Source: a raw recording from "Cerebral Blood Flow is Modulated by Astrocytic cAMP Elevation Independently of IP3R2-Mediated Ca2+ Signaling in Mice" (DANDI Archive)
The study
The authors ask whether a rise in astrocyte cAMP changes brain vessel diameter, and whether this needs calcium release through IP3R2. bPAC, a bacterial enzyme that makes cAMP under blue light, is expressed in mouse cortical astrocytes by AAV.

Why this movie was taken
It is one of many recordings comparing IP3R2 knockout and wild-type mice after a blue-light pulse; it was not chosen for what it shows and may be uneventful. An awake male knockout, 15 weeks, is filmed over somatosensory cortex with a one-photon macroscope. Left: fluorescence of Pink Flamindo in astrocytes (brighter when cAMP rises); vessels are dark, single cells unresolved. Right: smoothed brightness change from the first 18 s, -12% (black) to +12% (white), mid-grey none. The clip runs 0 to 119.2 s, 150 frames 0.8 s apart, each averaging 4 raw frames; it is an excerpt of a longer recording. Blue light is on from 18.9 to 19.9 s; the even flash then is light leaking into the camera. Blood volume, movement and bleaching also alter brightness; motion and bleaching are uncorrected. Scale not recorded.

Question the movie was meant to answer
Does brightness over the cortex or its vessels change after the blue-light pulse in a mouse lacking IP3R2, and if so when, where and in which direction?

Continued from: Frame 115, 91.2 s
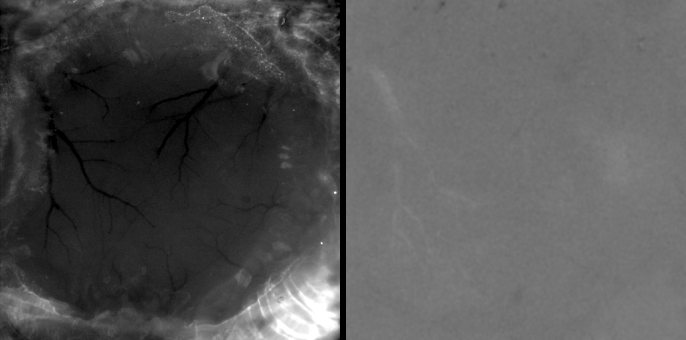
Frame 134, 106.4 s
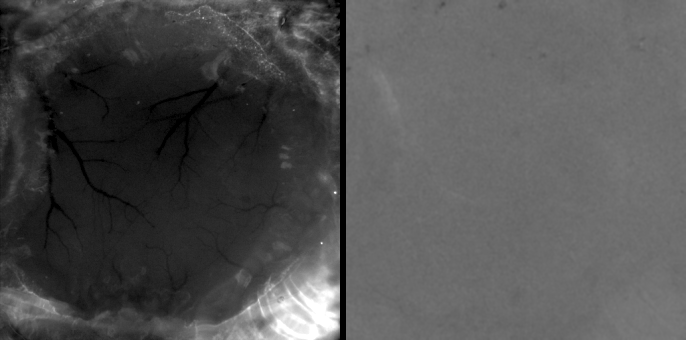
Astrocytes are probably near resting cAMP, and the last regional difference is small. The far side stays about half a percent brighter than the rest of the cortex to 104 s and shrinks slightly by 106.4 s, when it is hard to see, although it is itself more than 1% below baseline. Late local clearance by phosphodiesterases could leave such a residue, but so could a lasting regional difference in bleaching or blood volume, and this frame cannot choose between them. The rest of the cortex stays about 1 to 2% below baseline with small shared swings, so cAMP below rest still need not be invoked.

The side trunk's brightening fades in part by 96.0 s. At 101.6 s its main branch brightens again, together with the central tree and finer vessels, and this is largely lost by 103.2 s. A second, stronger brightening of the trunk follows at 104.8 to 105.6 s, again with the central tree, and has faded by 106.4 s. No displacement edges accompany either one, so movement is not needed; a shared drop in blood content or better oxygenation could explain them. More than 80 s after the pulse, such brief swings cannot be tied to bPAC, and vessel calibre shows no evident change.

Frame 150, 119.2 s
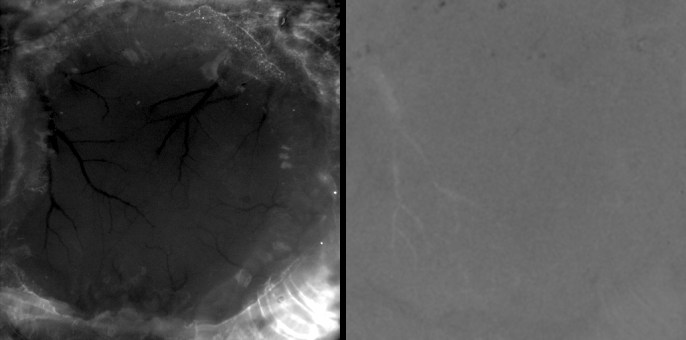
Astrocytes probably remain near resting cAMP to the end of the clip, 99 s after the pulse. The cortex stays about 1.5 to 3% below baseline, with almost no regional gain left, which uncorrected bleaching or drift can explain.

The vessels keep swinging. The side trunk's branches brighten at 108.8 s and peak at 109.6 s, joined by the central tree and far-side vessels, as the rim again shows the small displacement. The tissue then dips to nearly 3% below baseline at 111.2 s. This is the fourth such episode, after 6.4, 23.2 and 82.4 s; one came before the light, so they belong to the awake animal's own movement and blood flow. Around 113.6 to 114.4 s the two large trees turn faintly dark, and from 115.2 s the side trunk's branches brighten alone, most clearly at 119.2 s. These late changes could be slow vasomotion. The average bias toward brightness is small and expected: tissue that has dipped below baseline, perhaps by bleaching, makes vessels carrying little sensor look brighter.

Overall, this knockout shows a probable cAMP rise lasting tens of seconds. The vessels' slow darkening and recovery largely mirror that rise, and their faster swings resemble those before the pulse, so no secure pulse-locked vessel response is seen. Small calibre changes cannot be excluded.

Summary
Cortical astrocytes wrap blood vessels, whose tone is set by smooth muscle and pericytes. Here bPAC makes astrocytic cAMP directly, bypassing receptors, in a mouse lacking IP3R2. Before the pulse, the vessel trees already brightened and darkened by up to half a percent (3 to 17 s), while the tissue fluctuated by about one percent. The flash at 19.2 s was mainly leaked light. Once it ended, the cortex stood about 6 to 8% above baseline on average from 20.8 s, was highest near 28 s and still about 6.5% at 33.6 s, with most of the rim much nearer baseline. This probably reports Pink Flamindo sensing cAMP; photoswitching of the mApple-based sensor RdLight1 decays in about half a second (PMC11095934). The gain then fell to 1 to 4% at 56.0 s and was gone by about 76 s except for a weak far-side excess. Phosphodiesterases probably outpaced waning bPAC, though bleaching exaggerates the fall. The large vessels gained about a tenth less than the tissue beside them, so they looked darker until about 65 s and slightly bright later, without evident calibre change. Blood without sensor explains this slow course.

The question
The movie answers it partly. Cortical brightness clearly rises after the pulse: 18.4 s is near baseline, 20.8 to 33.6 s shows the broad gain, strongest in the lower cortex, and 56.0 s shows its decline. By 119.2 s the tissue is about 2% below baseline, which bleaching or drift can explain. Vessel brightness relative to tissue falls at the pulse and recovers as the tissue gain fades. The same course appears in other knockout and in wild-type recordings, so it mostly mirrors the sensor signal. Faster swings on top match those before the pulse in size. A small displacement recurs at 6.4, 23.2, 82.4 and 109.6 s, each time followed within about two seconds by a tissue dip, with a brightened vessel network most clearly after the first three. No secure pulse-locked vessel response remains. Vessels cannot be reliably measured for diameter here, and blue light alone can dilate arterioles in naive mice (PMC5290324), so one trial without a bPAC-free control cannot establish whether cAMP or IP3R2 matters.

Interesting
1. The gain outlasts the pulse by tens of seconds and fades unevenly. The far side starts weaker than the lower cortex (20.8 s), matches it by 64.8 s and stays about half a percent above the rest to 104 s. Another recording of the same mouse shows a similar far-side lag to about 74 s. Slower phosphodiesterase clearance, or regional bleaching or blood volume, could explain this. I am fairly confident of the pattern, less of its cause. Map expression and light, block phosphodiesterases, and compare a cAMP-insensitive sensor and bPAC-free mice.

2. Each small movement is followed by a stereotyped blood-like signal, seen before the light too (8.0 s) and again at 25.6 and 84.8 s. In awake mice, locomotion lowers haemoglobin in large draining veins before it rises in the cortex (PMC11931294). Confidence is moderate for the link to displacement, low for its cause. Record locomotion and whisking, with dual-wavelength haemoglobin imaging.

3. Before the pulse, a second tree darkens at 4.0 s while the side trunk brightens. Arterial dilation with a different venous response is possible; arousal may drive it. That tree shows no comparable darkening after the pulse. Confidence is low to moderate. Label arteries and measure diameter with two-photon imaging.

